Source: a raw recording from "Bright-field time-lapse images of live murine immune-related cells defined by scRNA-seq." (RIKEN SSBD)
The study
Single live mouse cells were filmed in bright field (Nikon Ti2-E, 20x objective), then isolated by an automated cell picker and profiled by single-cell RNA sequencing, which gave each cell its type. One set covers three cell lines (T cell, leukemia, hematopoietic progenitor), apparently imaged as a mixture (inferred from the file name); another covers primary blood mononuclear cells.

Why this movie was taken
It is one recording of many, made so that label-free images of live cells can be linked to a sequencing-defined type; it was not chosen for any event. This cell was assigned to the T cell line. No treatment, stimulus or control is recorded; medium, temperature and substrate are unknown. Greyscale transmitted light, one focal plane, no fluorescent marker: brightness is optical contrast and depends on focus. 30 frames, 1 min apart, 0 to 29 min. The single panel is a 32 x 32 µm crop, enlarged 4x from 100 x 100 pixels (0.08 µm per pixel as shown), so fine detail is limited. The crop appears re-centred on the cell in each frame (inferred), so travel across the dish cannot be read. Contrast is fixed; no frames were dropped or averaged.

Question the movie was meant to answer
What do the outline, size and internal bright-field texture of this cell look like over 29 min, and do they change?

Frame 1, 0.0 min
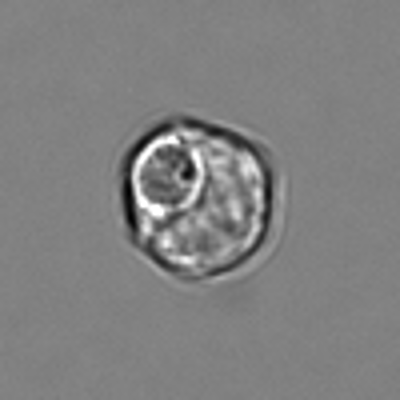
A single mouse T-line cell is being followed unlabelled, and the contrast comes from refractive index differences between medium, cytoplasm, organelles and nucleus. In lymphoid lines generally, a large nucleus fills most of the cell, leaving a thin cytoplasm with mitochondria and endolysosomes. Cortical actomyosin pulls the membrane round, and polarised actin growth makes a uropod or lamellipodium when the cell migrates. The recording asks how stable this outline and interior are over half an hour in a cell whose identity is then read from its RNA.

The cell is now compact and unpolarised: about 13 µm across, with a continuous edge that is slightly angular and no protrusion or blebs, so the cortex and membrane seem intact. Its most unusual part is a sharply bounded sphere about 5 µm wide pressed against one side, with a smoother interior than the mottled remainder and a dense body of about 1 µm near its inner wall. The sphere's wall is bright outside and dark inside, the reverse of the cell's own edge, which suggests a lumen less refractile than the cytoplasm. Nucleoplasm can also be less dense than cytoplasm (in HeLa and RPE cells, PMC7732746), but the nucleus should be larger and probably lies within the mottled region, though no envelope can be traced. I therefore read the sphere as probably a large fluid-filled vacuole, such as a swollen endosome or macropinosome. Engulfed material or a bleb lying over the cell remains possible, and one frame cannot tell stress from a tolerated vacuole.

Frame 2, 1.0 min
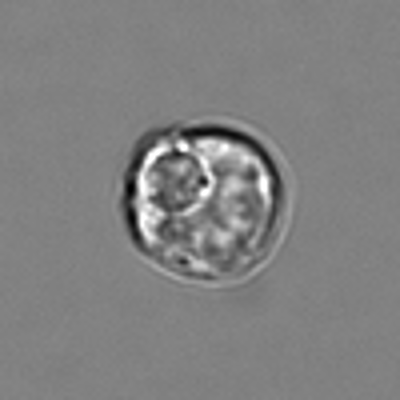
The cell has relaxed its angular outline into a rounder one within a minute while keeping about the same overall size, so its cortex is being actively remodelled rather than fixed; shifting actomyosin tension is the probable driver. A shallow notch now marks the edge beside the sphere, with a low bulge over it, but no lamellipodium or uropod has formed. The mottled region has changed its pattern, probably through organelle movement and cell rotation, though a small focus change would also contribute.

The sphere keeps its position and its width of roughly 5 µm, so it is neither swelling nor emptying on this timescale. Its dense body looks smaller and now sits in the inward-facing wall itself. A free particle in watery fluid should wander across the lumen in a minute, so it is probably attached to the wall or lies just outside it. The sphere's interior is no more textured than before, and its wall is still bright outside and dark inside, so a fluid-filled vacuole still fits best and engulfed material is not favoured.

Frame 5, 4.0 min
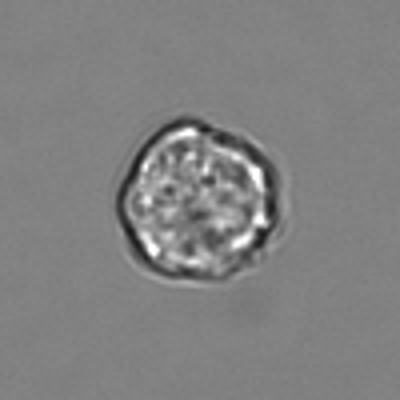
The cell is remodelling its surface within minutes, and its sphere has faded from view. The wall was patchy but still traceable around about three-quarters of its circumference at 2 min and had broken into fragments by 3 min. By 4 min granular texture filled its place. The cell edge and the internal contrast weakened over the same minutes, so a shift in depth, of the sphere or of the whole cell against the focal plane, is the simplest explanation. The cell stayed about 13 µm across, but emptying a 5 µm sphere would narrow it by only about 2%, so width cannot rule out discharge.

At 3 min the cell also pushed out a thin, clear flap roughly 2 µm deep on the side away from the sphere, with the dense body edge still visible behind it. By 4 min it had withdrawn, leaving a ragged margin and an angular outline. This fits a bleb or a brief actin-driven ruffle, not sustained polarisation.

The loss alone does not decide between vacuole and engulfed body. Retraction of a bleb lying over the cell, or vacuole collapse, remains possible but needs an event that would leave the cell otherwise unchanged.

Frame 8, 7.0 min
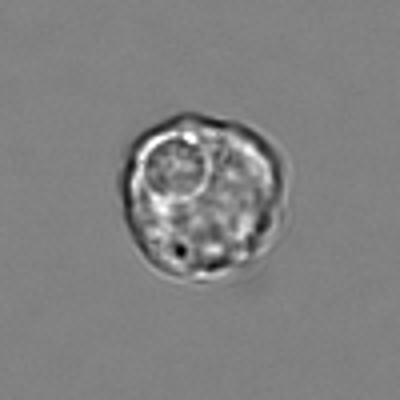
The cell has brought its sphere back into view. A partial wall returns by 5 min, stays patchy at 6 min, and by 7 min closes into a thin ring about 5 µm wide at the original site. Discharge and refilling to the same size and place in so short a time is unlikely, and so is a bleb that retracted and regrew identically. The sphere more probably left focus as the cell rocked or the organelle shifted in depth. The wall is again bright outside and dark inside, so the lumen still looks less refractile than the cytoplasm. A persistent vacuole fits best; a body engulfed within fluid is not excluded.

A dense body lies on the sphere's inward-facing wall at 5 min and clear of it at 6 min. If this is the earlier one, it was beside the wall, not fixed within the lumen. The dense granule across the cell at 7 min may be another.

The surface also stays active: a ragged, clear margin appears below the sphere at 6 min and is smoothed by 7 min, fitting another brief bleb or ruffle without lasting polarity. By 7 min dense patches and a clear fringe have formed at a different place, opposite the sphere.

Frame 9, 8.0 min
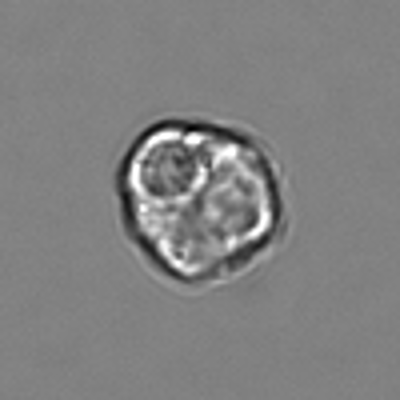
The cell is still reshaping its cortex without polarising: in a minute the low peak beside the sphere has flattened, and the margin opposite the sphere has straightened, giving an angular outline again at about 13 µm across. Uneven actomyosin tension probably drives this. The dense patches and clear fringe that stood opposite the sphere at 7 min now form a more continuous edge with a thin clear lip. This fits a small flap or fold being drawn back in.

The sphere keeps its site and width of roughly 5 µm, supporting a persistent body, though its wall is incomplete on the inward side. The dense granule across the cell stays in place but fades, probably by leaving focus, since edge contrast rose all round.

A partly bounded, mottled domain 5–6 µm across now appears beside the sphere. It may be the nucleus displaced to one side, but its outline is incomplete.

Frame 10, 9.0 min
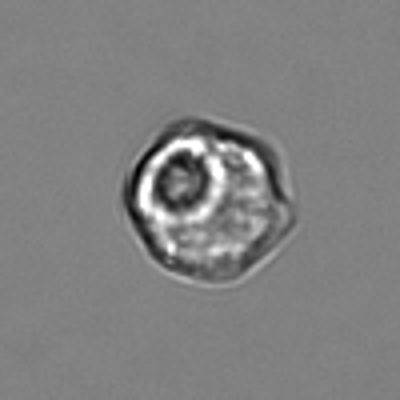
The cell has pushed out its margin opposite the sphere again, so the retraction I described at 8 min was followed within a minute by fresh protrusion. A thin, organelle-poor rim about 1–2 µm deep now runs along that side to a pointed corner, while the denser cell body stays behind it. The nearly straight edge and sharp corner fit a thin actin-supported sheet better than a bleb, which pressure would round out, though one frame cannot exclude a bleb. A low clear cap has also risen over the sphere, so surface activity is not confined to one pole and the cell is probably not yet polarised.

The sphere persists, its wall now traceable on the inward side except for a small gap. Its thicker ring and dark inner band probably reflect a shift in depth, not growth, because the lumen is still about 4.5 µm wide. The mottled domain beside it has lost its boundary, leaving its identification as the nucleus unsupported.

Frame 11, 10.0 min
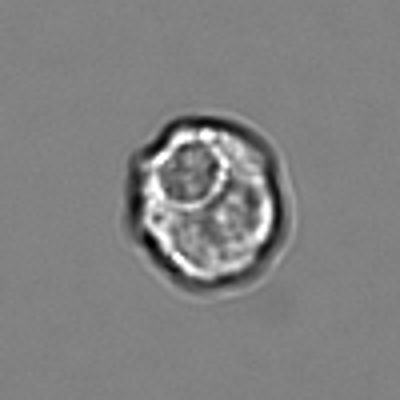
The cell has withdrawn the thin sheet opposite the sphere and rounded that side within a minute, so this protrusion, like the earlier ones, did not become a lasting front. The pointed corner and organelle-poor rim have gone, leaving a smooth, steep edge close around the granular cytoplasm. Loss of actin support followed by cortical contraction is the probable cause, though the broader edge fringe around the whole cell suggests some focus change too. Beside the sphere, the cortex instead bends inward into a shallow notch, with a low bulge below it, so surface tension still looks uneven.

The sphere's wall is thin and nearly continuous, and its lumen remains about 5 µm wide. The loss of the dark inner band without a clear size change supports a depth or focus effect at 9 min. A dense patch inside the inward wall resembles the body seen at 0 min, weakening my suggestion that it lay outside the lumen. A separate granule sits between the sphere and cell margin. The nucleus still cannot be traced.

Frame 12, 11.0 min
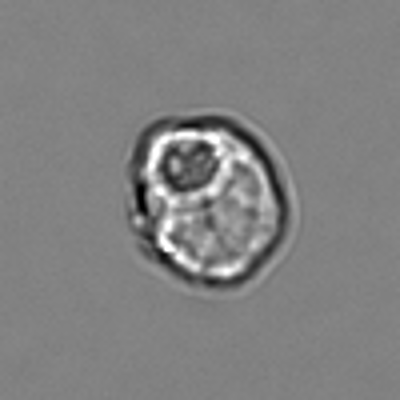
The cell has shifted its surface activity to the side flank below the sphere. The notch beside the sphere has filled out into a smooth contour, while just below it the steep edge of the cell body has drawn inward by about 1 µm, leaving a thin, ragged margin outside. A small refractile spot sits in this margin, close to where the dense granule lay at 10 min. It could be that granule at another depth, a membrane fold or attached debris. The low bulge has probably thinned into a ruffle or retracting flap. The opposite margin stays smooth, so the cell still has no lasting front.

The sphere's thick ring and dark inner band have returned, as at 9 min, and its lumen looks narrower, about 4–4.5 µm. Because that appearance reversed once before, a depth change is likelier than shrinkage. The dense patch on the inward wall is no longer distinct, while a bright patch appears toward the outer wall. This fits structured contents, but overlying cytoplasm could look the same.

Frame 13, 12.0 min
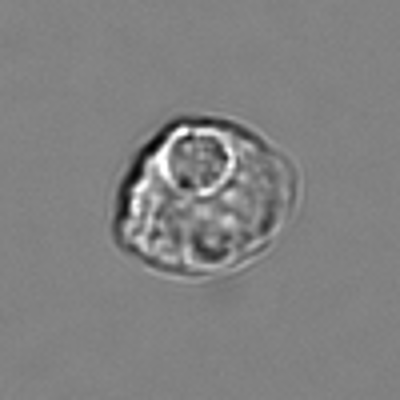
The cell has spread sideways within a minute: it now measures about 14–15 µm across the flanks but slightly less from the sphere to the opposite margin. The flank below the sphere, a thin ragged margin at 11 min, is now a broad corner filled with granular cytoplasm. That fits a protrusion being filled from behind better than the retracting flap I favoured. The other flank carries a clear rim about 1 µm deep with a faint edge, so both sides have extended and no single front leads. Actin-driven spreading or a local drop in cortical tension could do this, as could the cell rolling to show a longer profile.

The sphere's ring is thin and sharp again and its lumen is back to about 5 µm, supporting depth change over shrinkage. A dense body just under 1 µm lies inside its inward wall, as at 0 min, favouring structured contents. A dark crescent now bounds a rounded domain about 4 µm wide near the opposite margin. It could be a second vacuole or a nuclear lobe, and needs to persist before I name it.

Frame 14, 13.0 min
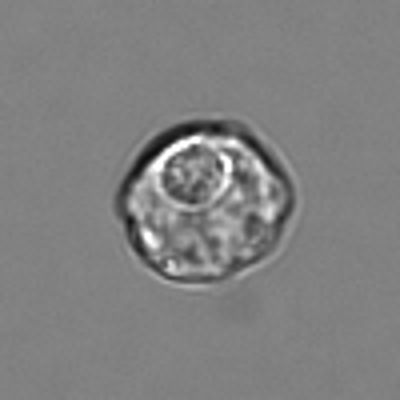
The cell has begun to reverse its sideways spread: the granular corner below the sphere has been drawn in and the clear rim on the other flank is replaced by a steep edge close to granular cytoplasm. It is still about 14–14.5 µm across the flanks, barely narrower than a minute ago, while its shortest dimension has lengthened, so the cell is rounding up by redistributing more than by shrinking. A blunt shoulder remains on each flank, with the margin dipping inward just below it. A band of uneven cortical contraction could produce this, as could the cell rolling; neither shoulder leads, so no polarity is evident.

The sphere keeps its closed wall and lumen of roughly 4.5–5 µm but now sits almost 1 µm deeper from the nearest margin, so it can shift within the cell or turn with it. Its interior is granular throughout and the dense body is no longer distinct, which suits mobile or structured contents, though overlying cytoplasm could still contribute. The dark crescent near the opposite margin has gone, so the second vacuole or nuclear lobe I considered is unsupported.

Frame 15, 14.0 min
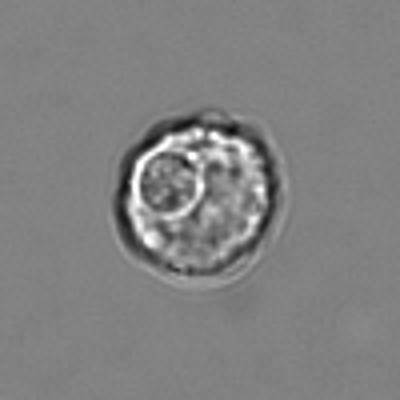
The cell has drawn in both shoulders and rounded up, from about 14 to 13 µm across the flanks, so the uneven contraction I proposed at 13 min did not persist. It still makes small protrusions: a clear bump roughly 2 µm wide, probably a bleb or small ruffle, has risen on the margin the sphere has moved away from, and a thin clear rim borders the side opposite the sphere. Neither leads.

The sphere has travelled about 2 µm along the periphery and now lies against one flank, its wall closed and its lumen about 4.5–5 µm. A dense patch inside its wall has turned the same way by a similar angle, which suits the whole cell rolling. I called this patch indistinct at 13 min, but it was already there, small, beside the thick wall. A bright patch near the margin has hardly moved, however; if it is the same structure, the sphere instead moved through the cytoplasm. The interior remains granular, still favouring structured contents without proving them.

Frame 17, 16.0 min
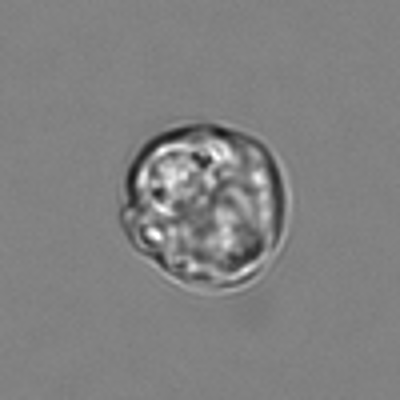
The cell keeps remodelling its cortex locally without polarising. The small bump on the sphere-side margin gave way to a broader clear bulge at 15 min, while a corner formed on the flank below the sphere. By 16 min the bulge has smoothed away and the corner is a thin, ragged lobe with a tiny clear bleb, probably where the cortex is weaker or actin is pushing.

That lobe holds a refractile body just over 1 µm across, ringed by a dark band, where the bright patch lay at 14 min. It could be a vesicle, lipid droplet or membrane fold.

The sphere's wall was closed at 15 min but is now only arcs, and its interior has turned from dark to bright. Because edges thinned around the whole cell and the wall returned after a similar loss at 2–4 min, a depth change is likelier than rupture. The dense patch stays by the inner wall, and a second dark spot has appeared across the sphere, favouring structured contents, though overlying granules could look the same.

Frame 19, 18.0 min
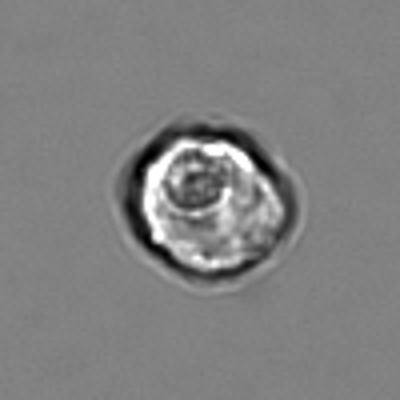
The cell has kept its sphere through a second disappearance, which argues against rupture at 16 min. No ring could be traced at 17 min, only granular cytoplasm, yet by 18 min a rounded boundary about 5 µm wide is back, nearer the cell's midline. Rocking of the cell or movement of the sphere in depth explains this better than emptying and refilling to the same size. The wall returns bright outside and dark inside, opposite to the cell edge, as it has whenever it was sharp, so the lumen still looks less refractile than the cytoplasm. The interior now holds a dark patch 2–3 µm across beside a bright crescent: particles or debris inside a fluid vacuole would do this, as would defocused cytoplasm, so it does not by itself favour an engulfed body.

The cortex also reshaped quickly. The ragged lobe gave way to a blunt shoulder by 17 min, with a notch about 1 µm deep above it; both had smoothed by 18 min, leaving an angular outline with no front. Uneven actomyosin contraction is the probable cause. The lobe's refractile body can no longer be followed. The much thicker edge suggests defocus or a taller, rounder cell, so apparent width is unreliable.

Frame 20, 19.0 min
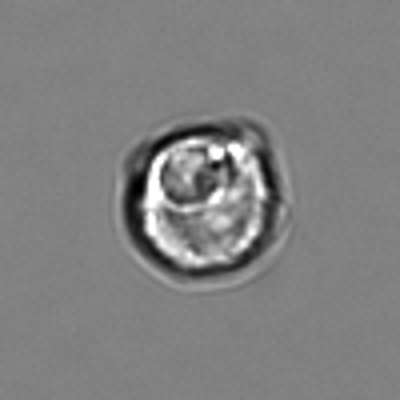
The cell has contracted its far flank, the side away from the sphere, and rounded up. Granular cytoplasm has withdrawn from the blunt corner there, narrowing the cell by about 1.5 µm across the flanks, while its length in the other direction barely changed. A thin clear fringe with a small point remains outside the retracted edge, and a clear bump roughly 2 µm wide has risen on the margin between sphere and flank. Local cortical contraction probably pulled the cytoplasm back and left a membrane fold. The bump could be a bleb raised by that pressure or a small ruffle; neither forms a lasting front.

The sphere keeps its site and width of about 5 µm, with a sharper inward wall, further supporting a persistent body. Its dark patch has shrunk toward the retracting flank as brighter material fills the other half, so its contents may be moving or turning, though cytoplasm above or below could look similar. Two refractile spots of about 1 µm now lie by its outer wall, near the bump; they could be vesicles, lipid droplets or membrane folds.

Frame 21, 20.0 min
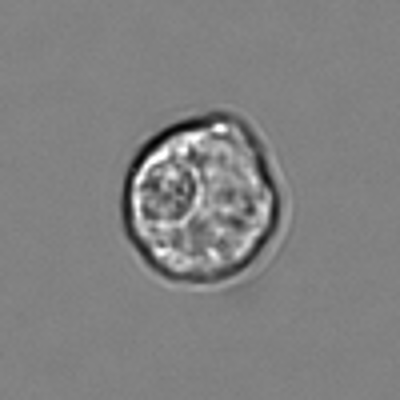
The cell has advanced granular cytoplasm into the clear bump between the sphere and the far flank, turning it into a blunt peak with a refractile spot of about 1 µm at its tip. Filling from behind suits a bleb being repopulated or an actin-driven bulge, and the straight flank below the peak suggests a taut cortex there. Cytoplasm also reaches the far margin again and its clear fringe has gone, so the contraction I described at 19 min has reversed or was partly a focus effect. The cell edge is much thinner now.

The sphere has moved about 2 µm to the near flank, a turn of roughly 40–45° around the cell's centre, keeping a 4.5–5 µm lumen. If the spot beside it and the spot at the peak are the earlier pair, both have turned the same way but by less, about 20–35°. Partial rolling of the cell with some independent movement of the sphere would fit, but the spots' identity is uncertain. The sphere's dark and bright halves have become fine mottling, consistent with contents seen at another depth or angle.

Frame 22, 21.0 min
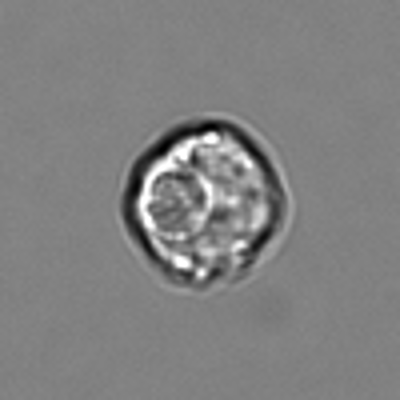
The cell has shifted its surface activity to the side opposite the peak. The smooth edge there has broken into dark patches and gaps, with a thin, ragged margin outside and two or three refractile spots close behind it. This resembles the margins at 6 and 11 min and probably reflects a small ruffle or bleb forming or folding back. Meanwhile, the peak has lowered into a blunter shoulder and its straight flank has bowed slightly outward, so the bulge did not become a front. Edge thickening elsewhere suggests some defocus.

The peak's refractile spot, the spot beside the sphere and the dark granule next to it remain in nearly the same arrangement, so these are probably real bodies and the cell rolled little this minute. The sphere has moved slightly inward, by under 1 µm, and its lumen is still about 5 µm wide. Its ring is now bright and nearly continuous, with a dark inner band along part of it, as at 9 and 11 min, so a depth change is likely. The finely mottled interior still leaves vacuole and engulfed body unresolved.

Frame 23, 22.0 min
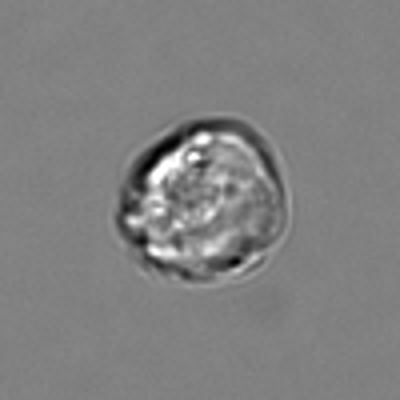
The cell has moved its strongest surface activity to the near flank, beside where the sphere lay. The smooth cortex there has broken into a ragged lobe about 2 µm wide with a refractile spot near its tip and smaller spots behind it, fitting a small bleb or ruffle that has drawn in vesicles or folded membrane. The flank above it has straightened, suggesting uneven cortical tension. Opposite the peak, the ragged margin has become a more continuous edge with a thin layered fringe to one side, probably a collapsing flap, so again no front has formed.

The sphere's ring has vanished for a third time, leaving a finely mottled patch about 4 µm wide, slightly further inward and bounded only by a bright arc. If this is the sphere, it has probably moved in depth; rupture cannot be excluded, though the ring returned after two earlier losses. Near the peak, the tip spot has turned only slightly, but the second spot has come nearly 1 µm closer to it, leaving them under 2 µm apart. The inclusions are therefore moving relative to one another, through the cytoplasm or in depth. A slight roll may contribute, but a large roll of a rigid cell would not account for this.

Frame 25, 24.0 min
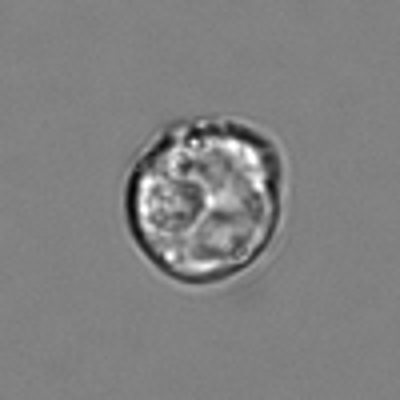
The cell has brought its sphere back into view after a third loss, so rupture at 22 min is unlikely. Its ring could not be traced at 23 min, but by 24 min a granular domain 4.5–5 µm wide lies against the near flank, about 2 µm outward from the mottled patch. Return at the same size fits movement in depth or rolling.

For the first time, bright partitions meet beside the sphere and separate it from a second domain about 4 µm wide; a third is less complete. These could be nuclear lobes, several vacuoles or cytoplasm squeezed between the sphere and nucleus. The sphere itself could therefore be a nuclear lobe, which I had not considered. An oval domain near the far flank at 23 min may be another view of them, but the link is uncertain. A dense body about 1 µm wide also stood near the margin opposite the peak at 23 min and is out of view by 24 min.

The cortex lengthened and became notched at 23 min, then rounded up at about 12.5–13.5 µm, probably through actomyosin contraction. The near-flank lobe has smoothed away while the former peak has turned ragged with tiny blebs or folds; still no front.

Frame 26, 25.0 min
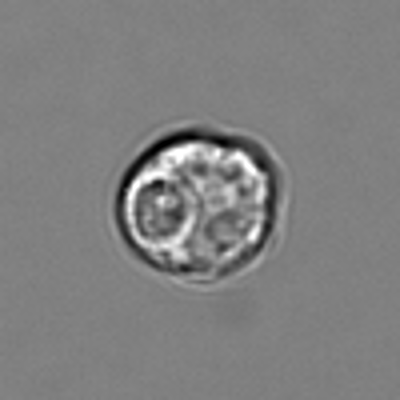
The cell has smoothed the ragged margin at its former peak within a minute and shortened by nearly 1 µm from there to the opposite side, while widening slightly across the flanks. Cortical contraction that reabsorbed the small blebs or folds is the probable cause, though a slight roll could also do this. On the opposite side a thin, layered fringe now lies outside the cell body, probably a collapsing flap or membrane fold, so there is still no front.

The sphere stays against the near flank, its wall again a thick, nearly continuous ring around a lumen about 4 by 5 µm. The partitions that met beside it have gone, leaving only a partly bounded domain about 3 µm wide. The sphere's repeatedly sharp, closed boundary therefore weakens the nuclear-lobe reading I raised at 24 min, without excluding it. Its lumen now holds a dark body of about 1 µm against the wall and a bright spot nearby, which suits particles or debris inside a vacuole as well as engulfed material, although focus has shifted too. The wall remains bright outside and dark inside, so the less refractile lumen still leans toward fluid.

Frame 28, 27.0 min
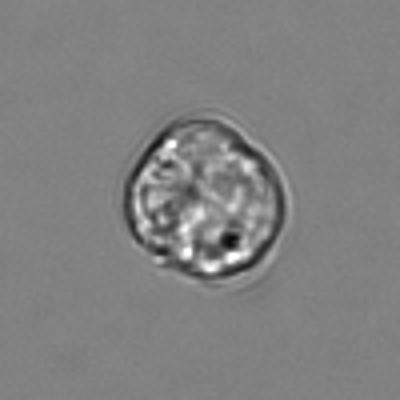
The cell has lost its sphere from clear view for a fourth time, but movement in depth is again likelier than rupture. At 26 min the wall was still a closed ring around a lumen of about 4.5–5 µm; by 27 min only an arc along the near flank remains, with bright and dark streaks in its place. The cell edge has thinned all round, so focus has changed too. Before the loss, the dark body and bright spot in the lumen had given way to several fine granules, consistent with contents turning or coming into focus.

A very dark body just over 1 µm wide now lies near the margin opposite the former peak, within about 1.5 µm of where a dense body stood at 23 min. It is probably the same lysosome or lipid droplet back in focus; nothing links it to the body seen inside the sphere.

The cell has lengthened by about 1 µm toward the former peak, where a low, organelle-poor dome rises above a shallow notch. Granular cytoplasm reached the opposite margin by 26 min, replacing the layered fringe. A tiny bleb or fold has since appeared below the near flank. Uneven cortical tension fits, still without a lasting front.

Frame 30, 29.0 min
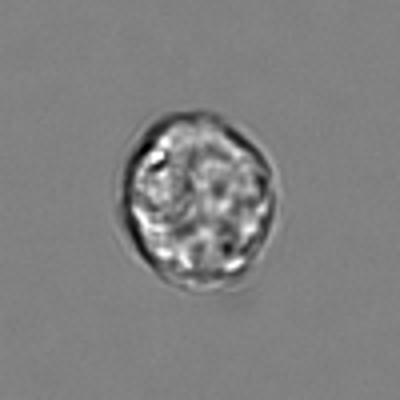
The cell ends the movie still remodelling its cortex and still without a lasting front. By 28 min the dome, its notch and the tiny fold below the near flank had smoothed away, while a small clear bump and a corner on the near flank came and went by 29 min. The cell is now slightly oval, nearly 1 µm narrower across the flanks, with a clear rim about 1 µm deep opposite the former peak. Flank contraction pushing out a bleb or ruffle is probable, though rolling could contribute.

The sphere was untraceable at 28 min. A granular domain about 4.5 µm wide, partly bounded by an inner arc, has since returned at its site, tentatively supporting persistence. The dark body has stayed within about 1.7 µm, so it is a real inclusion, fading probably by defocus.

Over 29 min the cell stayed roughly 12–14 µm across, with no lasting swelling, division or sustained blebbing. A faint particle just outside the cell kept its place beside it to within about 2 µm, so if that particle lies on the dish the cell has not migrated. The sphere's identity, and the nucleus, remain unresolved.

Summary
This unlabelled T-line cell stayed roughly round and about 12–14 µm across, with a brief widening to 14–15 µm at 12–13 min, while it remodelled its surface within minutes. Thin flaps, blunt bulges and small blebs or ruffles rose and were withdrawn: a clear flap at 3–4 min, a sharp-cornered sheet at 9–10 min, spread flanks at 12–14 min, a peak at 20–21 min and a dome at 27–28 min. Local actin growth, uneven cortical actomyosin tension and pressure-driven blebbing probably drove these, with cell rolling contributing. Sites changed, so no lasting front or uropod formed. In Arp3-depleted T cells a bleb grows in about 19 s and retracts in about 32 s (PMC7028084), so frames 1 min apart probably miss whole cycles.

Inside, a sharply bounded sphere sat toward the same side of the cell throughout. Its wall measured 5.1–5.4 µm across, with no trend, whenever it was sharp between 0 and 26 min. It faded around 4, 17, 22–23 and 27–28 min and returned at the same size after the first three losses; at 29 min only a partly bounded domain lies there. Movement in depth explains this better than rupture. A large fluid-filled vacuole is likeliest; an engulfed body is possible.

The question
The movie answers this partly. The cell's outline changed from minute to minute but always returned to a compact, unpolarised form, as 0, 9, 14, 21 and 29 min show. Its projected area varied by only a few percent with no lasting trend, though one focal plane cannot measure volume and edge width varied with focus. Its texture changed clearly: the sphere dominates most frames to 26 min, whereas mottled cytoplasm with a dense inclusion fills most of the cell at 29 min. How much of that is real reorganisation, rather than rolling or defocus, cannot be separated. The nucleus was never identified. Three other T-line cells in this set show no comparable sphere, so it is not a mark of the line.

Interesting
1. The cell holds a persistent 5 µm sphere. Its wall is bright outside and dark inside in every sharp view, opposite to the cell's edge, which suggests a lumen less refractile than cytoplasm and so favours fluid over a dense corpse, unless the sphere lies on the other side of focus. Nucleoplasm can also be less dense than cytoplasm (PMC7732746), but a 5 µm sphere is only about 6% of this cell's volume, small for a lymphoid nucleus. Mouse T cells do take up fluid by macropinocytosis (PMC6954116), and macropinosomes reach 10 µm but normally shrink as they mature (PMC9630563); this one did not. I am fairly sure it persists to 26 min, unsure what it is. Nuclear and lysosomal dyes, fluid-phase dextran and z-stacks would test this; pre-labelling the other two lines would reveal engulfment.

2. The sphere shifts by about 2 µm at 14 min and again at 20 min, roughly a 45° turn each time, yet stays within about a quarter of the cell's circumference. The cell therefore rocks and does not tumble freely in the plane of view. Neighbouring spots turn the same way but less, so partial rolling and internal transport both remain possible (low confidence). Tracking surface beads alongside organelles in 3D, with and without nocodazole, would separate them.

3. Protrusions recur at changing sites without a front, and the cell keeps its place beside a faint particle to within about 2 µm, so it probably did not migrate. The cell may lack adhesion or a directional cue, or be mildly stressed (moderate confidence in the pattern, low in the cause). Imaging LifeAct and a membrane marker on ICAM-1, with and without chemokine, plus a viability dye, would test this; myosin inhibition and frames every few seconds would help separate blebs from ruffles.

